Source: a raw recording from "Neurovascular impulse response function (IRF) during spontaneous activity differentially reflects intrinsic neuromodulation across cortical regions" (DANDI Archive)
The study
The authors image the dorsal cortex of awake, head-fixed mice through a wide-field microscope during spontaneous activity, and ask whether the coupling between neuronal activity and blood vessels depends on neuromodulation (norepinephrine or acetylcholine) and arousal, and differs across regions.

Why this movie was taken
It is one of many resting-state runs, not chosen for its content; it may be uneventful. Female Thy1-jRGECO1a mouse, no stimulus. Four simultaneous panels of one hemisphere (front up, midline left; may be rotated or mirrored), brighter meaning more: 1) neuronal calcium (jRGECO1a, -4.7 to +8.0% dF/F); 2) acetylcholine (GRAB-ACh, -2.0 to +5.0% dF/F); 3) total hemoglobin, i.e. blood volume (-2.4 to +3.2 uM); 4) deoxyhemoglobin (-3.9 to +6.9 uM). Vessel outlines or dimming in panels 1-2 can be artefacts. 188 frames over 37.4 s, about 0.2 s apart, each averaging two processed change-from-baseline frames; smoothed, brain-masked; single cells unresolved; scale unknown. Pupil (run median 0.58): 0.67 at first, about 0.58 from 3 to 16 s, up to 0.75 near 22 s, 0.61 at the end. Whisking: highest at 0-1.5 s, raised again around 24-27 s.

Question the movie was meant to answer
How do calcium, acetylcholine and hemoglobin vary over time and across the cortex, and how do they relate to each other and to pupil size and whisking?

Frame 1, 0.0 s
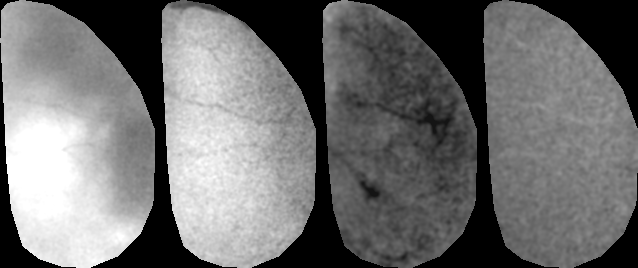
This is the dorsal cortex of an awake mouse, where excitatory neurons, cholinergic axons from the basal forebrain and the pial and penetrating vessels work as one system. Thy1-driven jRGECO1a reports calcium entering mainly excitatory pyramidal cells as they fire, pooled over many cells and their processes, and GRAB-ACh reports extracellular acetylcholine. In other work, local activity dilates arterioles within about one to two seconds, raising total hemoglobin and usually washing out deoxyhemoglobin; acetylcholine and norepinephrine can also alter vessel tone and neuronal firing. With no stimulus, the experiment asks how tightly blood follows neurons as arousal drifts, and whether that differs between regions.

The cortex starts in an aroused state, with whisking at its highest and the pupil above its median. Acetylcholine is high almost everywhere, as expected of diffuse cholinergic release. Neuronal calcium is more regional: it is strongest in posteromedial cortex, probably retrosplenial and neighbouring parietal or visual areas, and near baseline in frontal and lateral cortex. Blood volume has not matched this, since total hemoglobin is below baseline over most of the hemisphere, lowest along a branching lateral vessel, while deoxyhemoglobin is nearly uniform and close to baseline. Probably the vessels have not yet responded, but one frame cannot show that.

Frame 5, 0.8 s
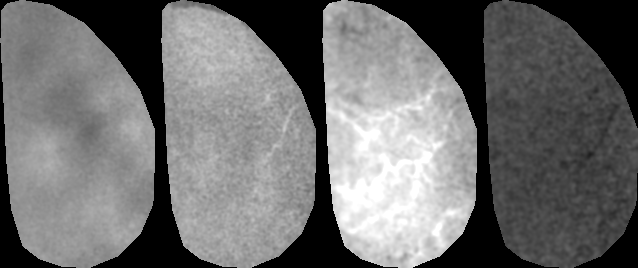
The vessels now answer the neuronal burst, which is itself ending. Posteromedial calcium halves by about 0.6 s and is down to roughly a third of its starting level by 0.8 s, and acetylcholine, after a maximum at 0.2 s, declines across the hemisphere while staying clearly above baseline. Total hemoglobin moves the other way: it rises first along a few fine branches, then through a branching network and the tissue around it, most strongly in posterior and medial cortex and least in the frontal region.

This broadly matches the region where calcium was highest, supporting the earlier suggestion that blood volume lagged behind activity. The branches are probably pial arteries dilating, since they gain hemoglobin without a matching deoxyhemoglobin rise. Deoxyhemoglobin instead drops almost uniformly, consistent with fresh inflow outpacing oxygen use, though its spread beyond the blood-volume hotspot suggests a more global influence too.

Whisking is reported only as an average over 1.5 s, so whether acetylcholine falls with it or ahead of it cannot be told here. The burst's onset was not recorded, so the true lag is unknown.

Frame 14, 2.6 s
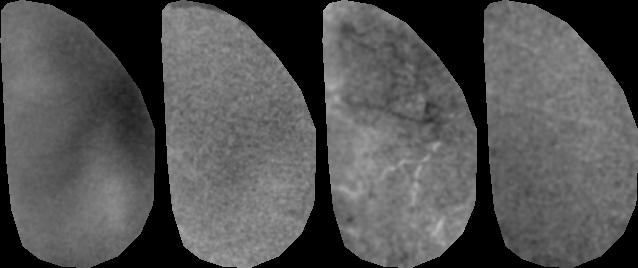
The first blood-volume response peaks and collapses, while a new patch of neurons fires in lateral cortex. Total hemoglobin is highest in posteromedial cortex at about 1.2 s, then falls steeply by 2.4 s. The tissue signal fades sooner than the branching vessels, which stay filled as thin lines, and frontolateral cortex drops below baseline. Deoxyhemoglobin reaches its low at 1.2–1.4 s, deepest in straighter vessels running from the midline, then returns to near baseline. These vessels, largely distinct from the hemoglobin-rich branches, are probably veins carrying better-oxygenated blood, which strengthens the arterial reading of those branches.

Calcium brightens laterally from 1.4 s, peaks at 2.0 s, then its focus shifts posteromedially and weakens as frontolateral neurons fall below baseline. This could be a travelling wave or successive areas firing; a whisker-related origin is only a guess. No matching blood-volume rise has appeared yet. Acetylcholine strengthens frontally, then declines broadly by 2.4 s; its bright vessel lines are probably hemoglobin artefacts.

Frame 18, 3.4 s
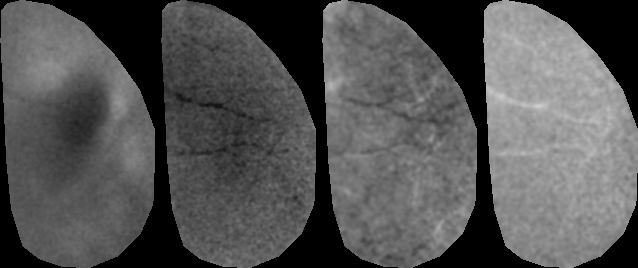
Cortical oxygenation now swings the other way as the blood-flow response ebbs. Deoxyhemoglobin climbs steadily across the whole hemisphere from near baseline to clearly above it, while total hemoglobin settles slightly below baseline, so oxyhemoglobin must be falling. Neurons probably keep drawing oxygen after arterial inflow has dropped back. The straight vessels from the midline now carry the most deoxyhemoglobin, strengthening their reading as veins. The posterior, probably arterial branches empty, but fine frontolateral branches gain blood by 3.4 s, possibly a weak, late answer to the lateral calcium near 2.0 s.

Acetylcholine falls to about baseline, lowest centrally, after whisking has eased and as the pupil narrows, consistent with waning arousal. Its dark lines match the veins and are probably absorption artefacts.

Neurons change faster and more locally: the whole hemisphere sinks well below baseline by 3.2 s, interrupted only by a lateral-edge spot at 3.0 s, and by 3.4 s frontal and lateral neurons have recovered to about baseline around a still silent central patch, probably sensorimotor.

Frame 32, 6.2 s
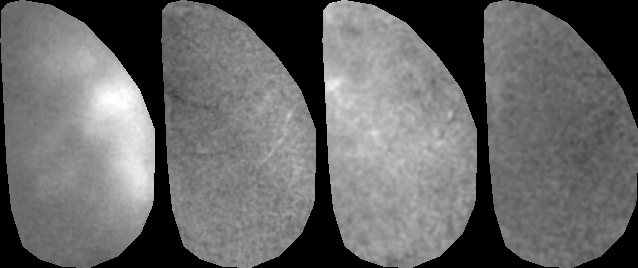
A brief acetylcholine pulse arrives together with posteromedial firing, and blood supply recovers with it, while the pupil stays narrow. Acetylcholine sinks about 1% below baseline, most clearly frontally, until 5.2 s, then jumps within 0.4 s to a maximum at 5.6 s, strongest posteriorly, where calcium rises in the same frames. It has partly receded by 5.8-6.0 s, with a smaller second rise at 6.2 s. Whisking is slightly raised between 4.5 and 6 s without pupil dilation, so a small movement may have triggered the pulse; cholinergic axons follow whisker movements in other work [PMC10238096].

Deoxyhemoglobin stays high, with veins most prominent near 4.0-4.8 s, then falls to about baseline by 6.2 s. Total hemoglobin climbs across the hemisphere from 5.4 s, highest frontomedially and centrally, so inflow is probably again outpacing oxygen use. The vein lines in the acetylcholine signal fade with deoxyhemoglobin, so absorption contributes there, but the pulse starts while deoxyhemoglobin is still high and cannot be absorption alone.

Lateral neurons alternate between silence at 3.8 s, a focal burst at 4.4 s, silence at 5.0-5.2 s and a strong anterior-to-posterior band at 6.0-6.2 s. That last burst follows the onset of the blood rise, so it cannot have started it. The posteromedial activity and acetylcholine pulse, or the drive behind both, are better candidates, although the blood changes so soon that slower vessel dynamics must also contribute.

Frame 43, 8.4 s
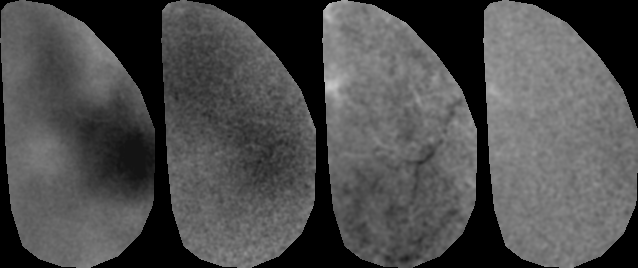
The cortex completes a second wave of oxygenation while its neurons follow a much faster rhythm. Total hemoglobin stays high until about 6.8 s, and deoxyhemoglobin bottoms out at 6.8-7.2 s, lowest in the midline veins, which again suggests that well-oxygenated blood is draining through. Both then reverse: posterior blood volume falls below baseline, the oblique lateral vessel darkens, and deoxyhemoglobin rises almost uniformly. This low comes about 6 s after the first, which could reflect slow vasomotion, but it also follows the acetylcholine and posteromedial calcium pulse at 5.6 s by 1.2-1.6 s, about as long as the first low followed the opening burst. Two cycles cannot separate these.

Lateral neurons surge again at 7.2 s, together with a frontomedial patch. Firing then jumps to frontolateral cortex at 7.8-8.0 s, and by 8.4 s lateral cortex is deeply quiet, perhaps a synchronized, down-state-like pause. Lateral blood volume falls in absolute terms, but less than the rest of the hemisphere, and frontolateral blood holds up while posterior blood drops, so weak local coupling is probably hidden under the hemisphere-wide ebb.

Acetylcholine dips medially at 6.6-7.0 s, recovers by 7.2 s, then falls frontally and laterally, partly matching the calcium trough. Shared state or optical crosstalk could explain that match; the bright vein lines are probably reduced absorption.

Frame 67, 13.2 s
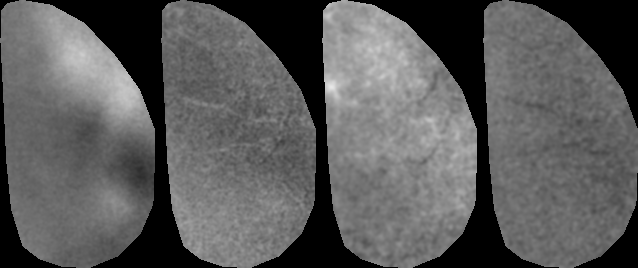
The cortex starts a third, shallower wave of oxygenation, with blood volume following neurons locally. Frontolateral neurons fire repeatedly at 9.2-9.8 s, and total hemoglobin rises around them by 10.2 s, well above the rest of the hemisphere by 10.6 s. Frontomedial and lateral neurons then burst together from 10.6 to 11.8 s, strongest at 11.0-11.2 s, as they did at 7.2 s, and by 12.0-12.4 s blood volume is raised across frontal, central and lateral cortex but not posteromedially. The lag of roughly one second or slightly more fits neurovascular coupling.

Deoxyhemoglobin peaks near 9.0-10.0 s, then falls only to about baseline by 12.4-13.2 s, dipping slightly below it laterally and in the veins. This low is far weaker than those at 1.3 and 7 s, although the interval of about 6 s is similar.

Acetylcholine plunges by 10.0 s, deepest frontomedially, rebounds by 10.4 s and rises again at 12.4-12.8 s, highest posteriorly, with a small posteromedial calcium rise, while the pupil stays narrow. Since deoxyhemoglobin is nearly uniform, absorption alone is unlikely to explain that regional pattern. Calcium keeps switching between areas within a second, with lateral neurons quiet again at 12.6-13.2 s.

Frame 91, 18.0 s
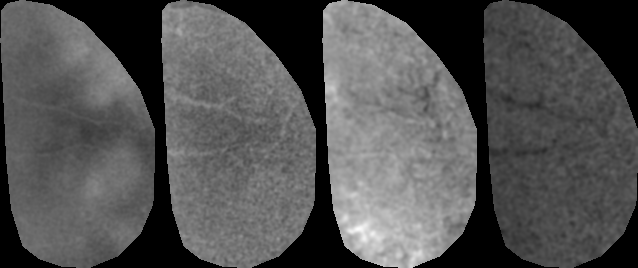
The cortex leaves its narrow-pupil state in a coordinated surge of acetylcholine and posterior neurons, with blood following. First, supply ebbs: deoxyhemoglobin climbs until about 15.6 s and stays raised to 16.6 s, posterior cortex and the oblique lateral vessel lose blood, and acetylcholine sinks frontally. Lateral and central neurons fall silent by 14.8 s and central ones rebound at 15.6 s. At 16.0 s the whole hemisphere drops into its deepest pause so far, most extreme laterally and frontolaterally. Central and lateral neurons rebound within 0.2-0.4 s and frontomedial ones by 16.4-16.6 s, as if released from a down-state-like pause.

At 16.8-17.0 s posterior neurons fire strongly and acetylcholine rises everywhere, most posteriorly, in the same frames. Blood volume is then highest in posteromedial cortex at 17.8-18.0 s, about a second later, consistent with neurovascular coupling, though acetylcholine could also contribute. Vein lines were dark at the acetylcholine peak, so low deoxyhemoglobin absorption is unlikely to explain it. The pupil and whisking both rise in the averages covering 16.5-18 s, so the pulse probably belongs to a small arousal event.

Deoxyhemoglobin falls well below baseline by 18.0 s, lowest in the veins, while acetylcholine has already receded to a moderately raised level.

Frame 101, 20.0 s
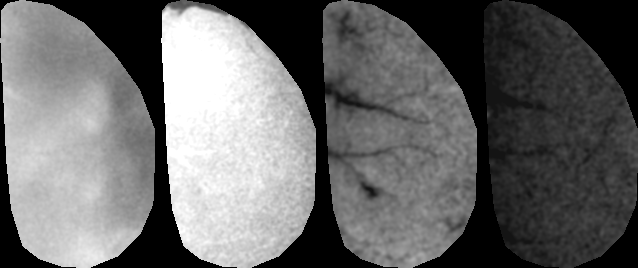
The cortex enters a strong, hemisphere-wide cholinergic surge as arousal rises. Acetylcholine increases in two steps, to a first peak at 18.8 s and then, after a partial ebb, to a higher one at 20.0 s, reaching the display limit frontomedially. The pupil is widening through this time and whisking is already modestly raised over 16.5-21 s, so the surge accompanies movement and arousal; averages over 1.5 s cannot show which leads. Cholinergic axons track both whisking and pupil in other work [PMC10238096].

Neurons fall below baseline almost everywhere at 18.4 s. Posteromedial cells then fire strongly with each acetylcholine step, at 18.8 s and again at 19.8-20.0 s together with central cortex, while a sharply bounded lateral area fires between them at 19.4-19.6 s and quietens by 20.0 s. Calcium thus shares the state change but stays regional.

Blood does not simply follow: the posterior hemoglobin hotspot fades, while deoxyhemoglobin stays low and drops further at 19.8-20.0 s instead of rebounding. The midline veins and a posteromedial branch that joins the second vein lose total hemoglobin from about 18.6-18.8 s, deepest at 20.0 s. Faster drainage or venous compression could contribute. Brain movement may exaggerate the last, abrupt step and the acetylcholine jump with it, though the frontal rim of the field does not share that jump, so it is not a whole-field brightness change.

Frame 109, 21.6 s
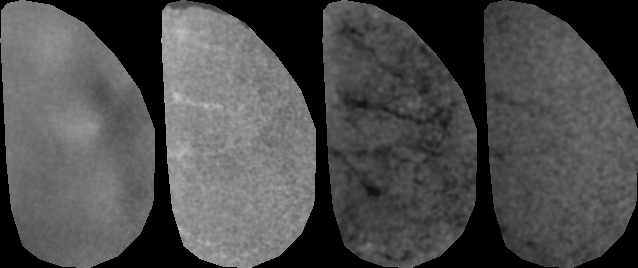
The cortex loses its blood and oxygen supply as arousal nears its pupil peak. Through 21.0 s deoxyhemoglobin stays very low, reaching the lowest level so far at 20.8 s, and total hemoglobin stays close to or slightly below baseline. By 21.6 s deoxyhemoglobin has regained about two thirds of that drop and total hemoglobin has fallen well below baseline almost everywhere, darkening along fine frontal and lateral branches and the midline veins, so oxyhemoglobin must have fallen sharply. Noradrenergic arterial constriction is plausible, since it accompanies arousal in other work, but norepinephrine is not measured here. The prolonged low departs from the roughly 6 s spacing; it follows the posteromedial bursts at 18.8 and 20.0 s, so summed responses to repeated activity could have extended it.

Acetylcholine falls from its peak by about 40% within 0.4 s, then stays moderately raised. The fall is spread over several frames, so much of the peak may be real release, although movement could have added to it.

Neurons shift from medial to lateral and frontolateral firing by 20.6 s. By 21.4 s frontolateral cells fall silent, leaving a weak central focus at 21.6 s. Blood volume falls despite this firing, so local activity alone cannot explain it.

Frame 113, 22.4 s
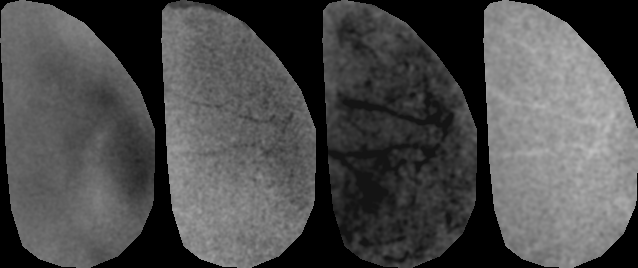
The cortex moves into a deep loss of blood supply just as arousal peaks. Total hemoglobin keeps falling, progressively widening the depleted zone around the branching vessels and the posteromedial cortex, while deoxyhemoglobin climbs within 0.8 s from near baseline to well above it. Oxyhemoglobin must therefore be dropping steeply, as expected if arterial inflow is throttled while tissue still draws oxygen. The smooth progression makes a movement jolt unlikely. Because the pupil peaks near 22 s, noradrenergic constriction remains plausible. Some depleted vessels overlap the deoxyhemoglobin-rich vein lines, so veins probably shrink too, and my arterial reading of all the branches was too simple.

Acetylcholine subsides before the pupil does, falling most in frontal and lateral cortex and staying higher posteriorly. The nearly uniform deoxyhemoglobin cannot explain that gradient, though the dark vessel lines are probably absorption.

Neurons burst at the frontolateral edge and posterolaterally at 22.0 s, then lateral cells fall silent by 22.4 s. Blood shows no local rise yet.

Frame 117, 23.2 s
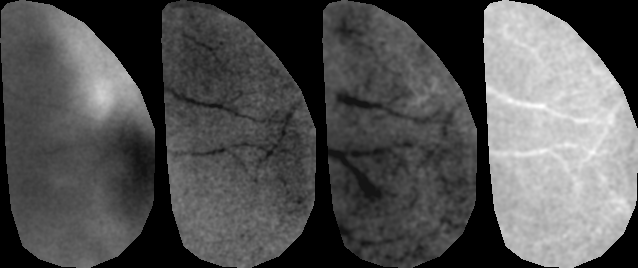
The cortex stays starved of oxygen even as its blood volume begins to recover. Deoxyhemoglobin climbs well above baseline everywhere, highest in the veins, while total hemoglobin rises only partly from its low. Oxyhemoglobin must still be falling, so the blood regained so far is probably mostly deoxygenated. The recovery is in the tissue, led by frontolateral cortex, while the midline veins themselves remain the most depleted lines: they hold less blood, but what they hold is poor in oxygen. The depleted posteromedial branch runs into the second midline vein and carries a faint deoxyhemoglobin line of its own, so it is probably a venous tributary, as emptied as the veins it feeds.

Neurons shift quickly: a central focus fires at 22.6 s beside quiet frontolateral cortex, which then activates at 22.8 s and intensifies into a sharp focus by 23.2 s. Lateral cells behind it remain deeply silent. Frontolateral blood volume rises from 22.8 s and fine branches fill by 23.2 s, perhaps answering the 22.0 s edge burst, since the newest focus is too recent.

Acetylcholine keeps falling, below baseline frontally but still slightly above it posteriorly. Absorption sharpens its vein lines and may exaggerate the decline.

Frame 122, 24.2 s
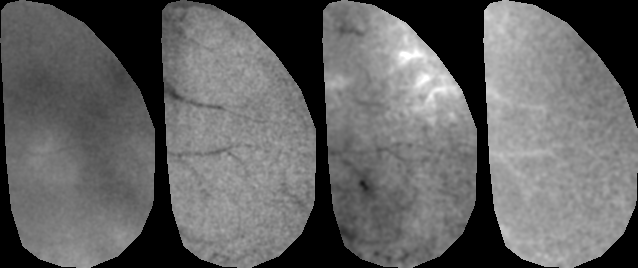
The cortex gets its blood supply back, first where neurons have just been most active, and then acetylcholine jumps near the time whisking resumes. Total hemoglobin rises from frontolateral cortex, where branches fill brightly by 24.0 s, about a second after the calcium focus began building there. This fits local arteriolar dilation, with the 22.0 s edge burst perhaps contributing. The rest of the cortex recovers less. The midline veins refill partly, and the posteromedial branch, probably a venous tributary, refills until only a small depleted spot remains. Deoxyhemoglobin falls everywhere but remains above baseline, so inflow is starting to clear the oxygen debt.

Silent lateral neurons rebound into a burst at 23.6 s, then the frontolateral focus broadens, and by 24.0 s most cells are near baseline.

Acetylcholine is lowest frontally at 23.4 s, then jumps across the hemisphere between 23.8 and 24.0 s. It is still raised at 24.2 s, favouring real release, although movement or easing absorption may enlarge it. In the same step frontolateral and lateral calcium collapses while posteromedial calcium recovers, so the change looks like a switch from lateral bursts to a more aroused, posterior pattern.

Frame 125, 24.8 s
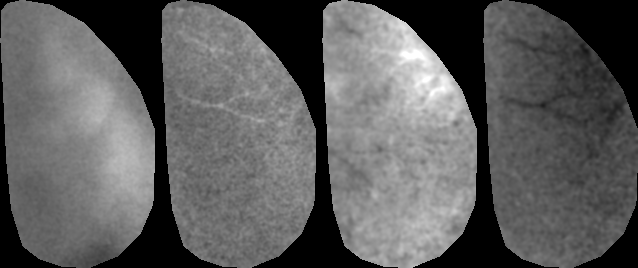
Oxygen-rich blood now floods frontolateral cortex and drains across the hemisphere. Deoxyhemoglobin falls from above baseline to below it within 0.6 s, first laterally, beside the branches that have been full since 24.0 s. The frontal vein's lateral tributaries become oxygenated by 24.6 s, while its midline end clears last. This sequence traces drainage toward the midline and strongly supports its identity as a vein. Total hemoglobin remains highest frontolaterally but rises posteriorly too, and the depleted posteromedial spot disappears by 24.4 s, so supply is probably recovering widely.

Neurons fire at the lateral edge from 24.4 s, then along a broad frontal-to-lateral band by 24.8 s, while the posterior pole quietens. Whisker-related activity is possible, but this burst is too late to have started the washout.

Acetylcholine dips briefly at 24.4 s and recovers by 24.6 s, staying about 1% above baseline throughout, so the rise that began at 24.0 s is sustained while whisking is raised. Its vein lines reverse as deoxyhemoglobin clears, confirming absorption there.

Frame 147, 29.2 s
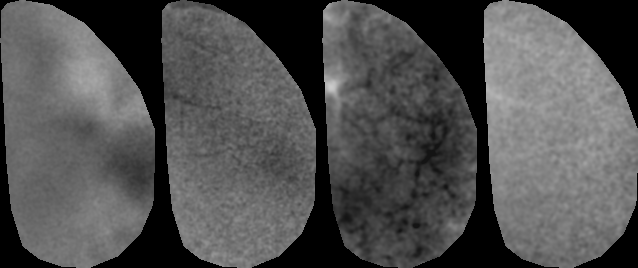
The cortex takes one more pulse of well-oxygenated blood as whisking ends, then loses its supply. Near 25.4 s the veins drain their most oxygen-rich blood while the lateral vessel begins to empty, and deoxyhemoglobin briefly returns above baseline at 26.6 s. Blood volume then rises across the hemisphere from 26.8 s to a maximum at 27.2-27.4 s, when the veins swell, most at the midline end of the frontal vein. By 27.8 s these veins are full yet low in deoxyhemoglobin, so inflow is outpacing oxygen use. The branching network then empties and deoxyhemoglobin climbs above baseline by 29.2 s. The midline spot stays full, perhaps from venous pooling or a shift of the brain.

The low at 27.8-28.0 s comes only about 2.6 s after the previous one, too soon for a free-running 6 s cycle, and about 2 s after an acetylcholine jump at 25.8-26.0 s that posteromedial and central neurons shared. An arousal-linked drive explains that timing better. The pupil peaks again over 27-28.5 s, and blood volume collapses afterwards as it did near 22 s, so noradrenergic constriction remains possible though unmeasured.

Lateral and frontolateral neurons burst from 27.2 to 27.8 s, but blood there is falling by 27.6 s, so the hemisphere-wide change outweighs any local response. Acetylcholine subsides by 27.0 s and ends lowest frontally as lateral neurons fall silent.

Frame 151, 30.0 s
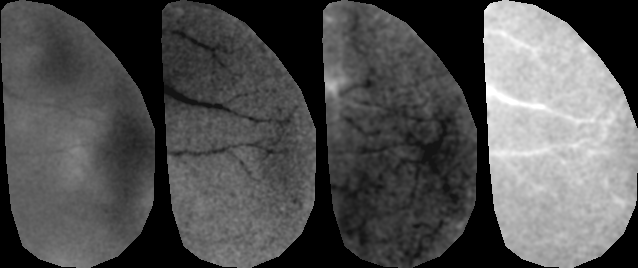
The cortex sinks into a deep oxygen trough because arterial supply falls faster than oxygen use. Deoxyhemoglobin climbs across the hemisphere to more than 4 uM above baseline, with the veins highest out to their lateral tributaries. Total hemoglobin keeps falling until 29.8 s, emptying the lateral trunk and posterior network most, then levels off. Oxyhemoglobin must therefore be dropping sharply. This high approaches the level reached near 23.4 s about 6-7 s earlier, which would fit slow vasomotion, but it also follows a second pupil peak and a whisking bout, so waning arousal is as plausible.

Lateral neurons stay silent throughout, about as deeply as in earlier pauses of a second or more, so reduced local demand may add to the lateral blood loss. Frontolateral cells fall quiet at 29.4 s, fire again at 29.6-29.8 s and then stop, while a central-posterior focus appears at 29.8 s. Neither focus gains blood yet.

Acetylcholine declines, lowest frontally. Its vein lines darken in step with deoxyhemoglobin and faintly cross the calcium signal too, so absorption probably exaggerates the fall, though not its frontal bias.

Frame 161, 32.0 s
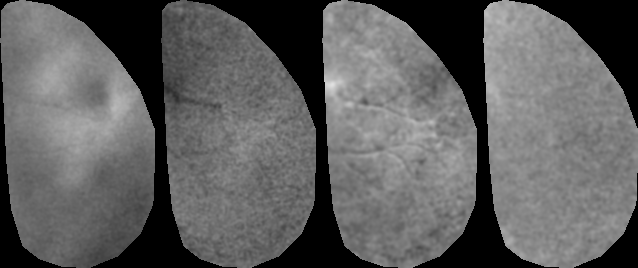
The cortex passes its oxygen low and blood supply recovers within about a second. Deoxyhemoglobin peaks at 30.6 s, most extreme frontomedially, then falls steeply but is still modestly above baseline at 32.0 s. It clears from lateral tissue and tributaries before the midline ends of the veins, again tracing venous drainage. Total hemoglobin recovers broadly by 31.2 s and outlines the branches by 32.0 s, so renewed inflow is probably washing out the deoxygenated blood.

Lateral and frontomedial neurons rebound at 30.2-30.4 s, with a brief acetylcholine rise at 30.4 s, most posteriorly. Lateral neurons then burst strongly from 31.0 to 31.6 s, before activity shifts to a frontal-central band. The strong burst coincides with the blood recovery, so it probably did not start it; the 30.2-30.4 s event or slow vasomotion could have.

Apart from that rise, acetylcholine falls to its low at 31.6 s, deepest frontomedially, even as deoxyhemoglobin clears, so absorption alone cannot explain this decline. It then partly rebounds. A slightly brighter lateral patch follows the calcium burst without delay, which could be local release but also fits the crosstalk of jRGECO1a into the acetylcholine channel known for such two-colour systems [PMC11177117].

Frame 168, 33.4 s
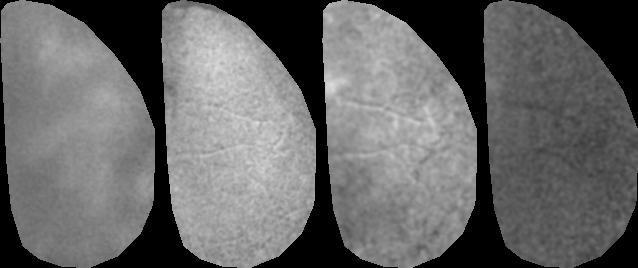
The cortex refills with oxygenated blood while acetylcholine arrives in two brief pulses, each as frontal and lateral firing fades. Deoxyhemoglobin stays about 1 uM above baseline until 32.6 s, then falls to slightly below it by 33.4 s. Total hemoglobin is raised more in frontal and central cortex than in posteromedial cortex, which stays near or just below baseline. That pattern fits dilation following the lateral and frontal-central firing of 31-32 s, on top of a global inflow that could be vasomotion or a response to the shared arousal drive.

Acetylcholine jumps hemisphere-wide at 32.2 s, stays raised to 32.6 s, recedes by 33.0 s and jumps higher at 33.4 s, while whisking is raised over the same seconds. The frontal-central calcium band fades with the first jump, as posteromedial calcium rises slightly. Frontolateral neurons then burst at 33.0-33.2 s, and that activity halves with the second, as in the 24.0 s switch. Cholinergic desynchronization is plausible. However, vein edges sharpen in total hemoglobin at 33.4 s, so movement may inflate that second change; the first shows no such vascular jump. The frontolateral burst is too recent for its own blood response. Vein lines in the acetylcholine signal again reverse as deoxyhemoglobin clears, an absorption effect.

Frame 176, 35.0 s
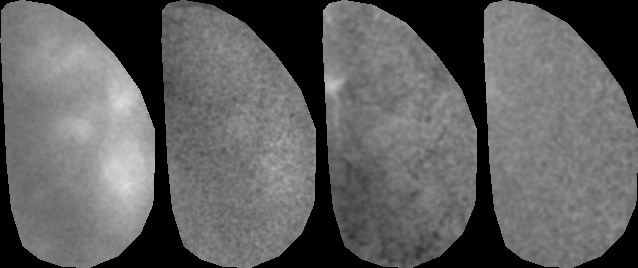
The cortex loses its extra blood and oxygen while neuronal firing and the acetylcholine signal alternate about once per second. Frontolateral neurons burst at 33.8-34.0 s as acetylcholine falls, and they quieten at 34.2-34.4 s as it jumps across the hemisphere. Lateral neurons rise from a brief lull at 34.4 s to strong firing by 34.8 s as it falls again, leaving lateral and central foci at 35.0 s. Cholinergic suppression of synchronized bursts could produce this, but the signal loses more than half its height in 0.2 s after 34.4 s, probably too fast for the sensor to release acetylcholine, and paired dark and bright vein edges at 34.4 s suggest movement. The earlier note therefore leaned too heavily on distinct acetylcholine pulses. A local acetylcholine brightening over the lateral burst again could be release or crosstalk.

Deoxyhemoglobin rises uniformly from slightly below baseline to slightly above it. The lateral vessel empties from 34.0 s, and posteromedial cortex becomes most depleted. Inflow is probably ebbing; the shallow low at 33.4-33.8 s came about 6 s after the one near 27.8 s and 1-2 s after the acetylcholine rise at 32.2 s, so either vasomotion or that drive could have set it. The lateral burst is too recent for its own blood response.

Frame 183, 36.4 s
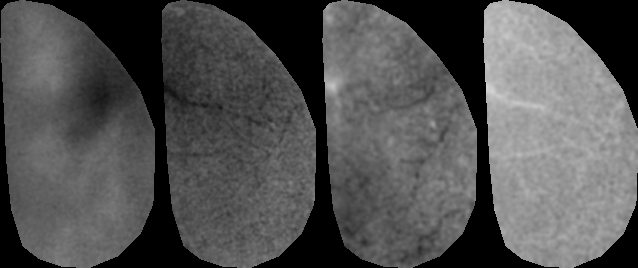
The cortex slides toward another oxygen trough while its neurons pause, burst and fall quiet again. The 35.0 s foci fade, calcium drops below baseline almost everywhere by 35.6 s, and lateral and frontomedial neurons then fire together, peaking at 36.2 s. Frontolateral cells between them stay silent, most deeply at 36.4 s as both bursts collapse. The same pairing appeared at 7.2 s and around 11 s, so these areas are probably linked, perhaps as whisker sensory and motor cortex.

Deoxyhemoglobin climbs further above baseline, highest in the veins, and the lateral trunk empties. Inflow is probably ebbing; this rise about 6 s after the 30.6 s peak fits vasomotion. Lateral cortex keeps slightly more blood than the rest of the hemisphere from 35.2 s, after the 34.8-35.0 s firing, while posteromedial cortex is the most depleted, so a small local response may ride on the global ebb. Movement may explain the veins' brief filling at 35.4 s.

Acetylcholine falls sharply by 35.6 s, most in frontal and central cortex. Its lateral brightening appears and vanishes with the calcium burst, faster than GRAB-ACh usually decays, which favours optical crosstalk from jRGECO1a, known in such two-colour recordings [PMC11177117], over the local release I allowed earlier.

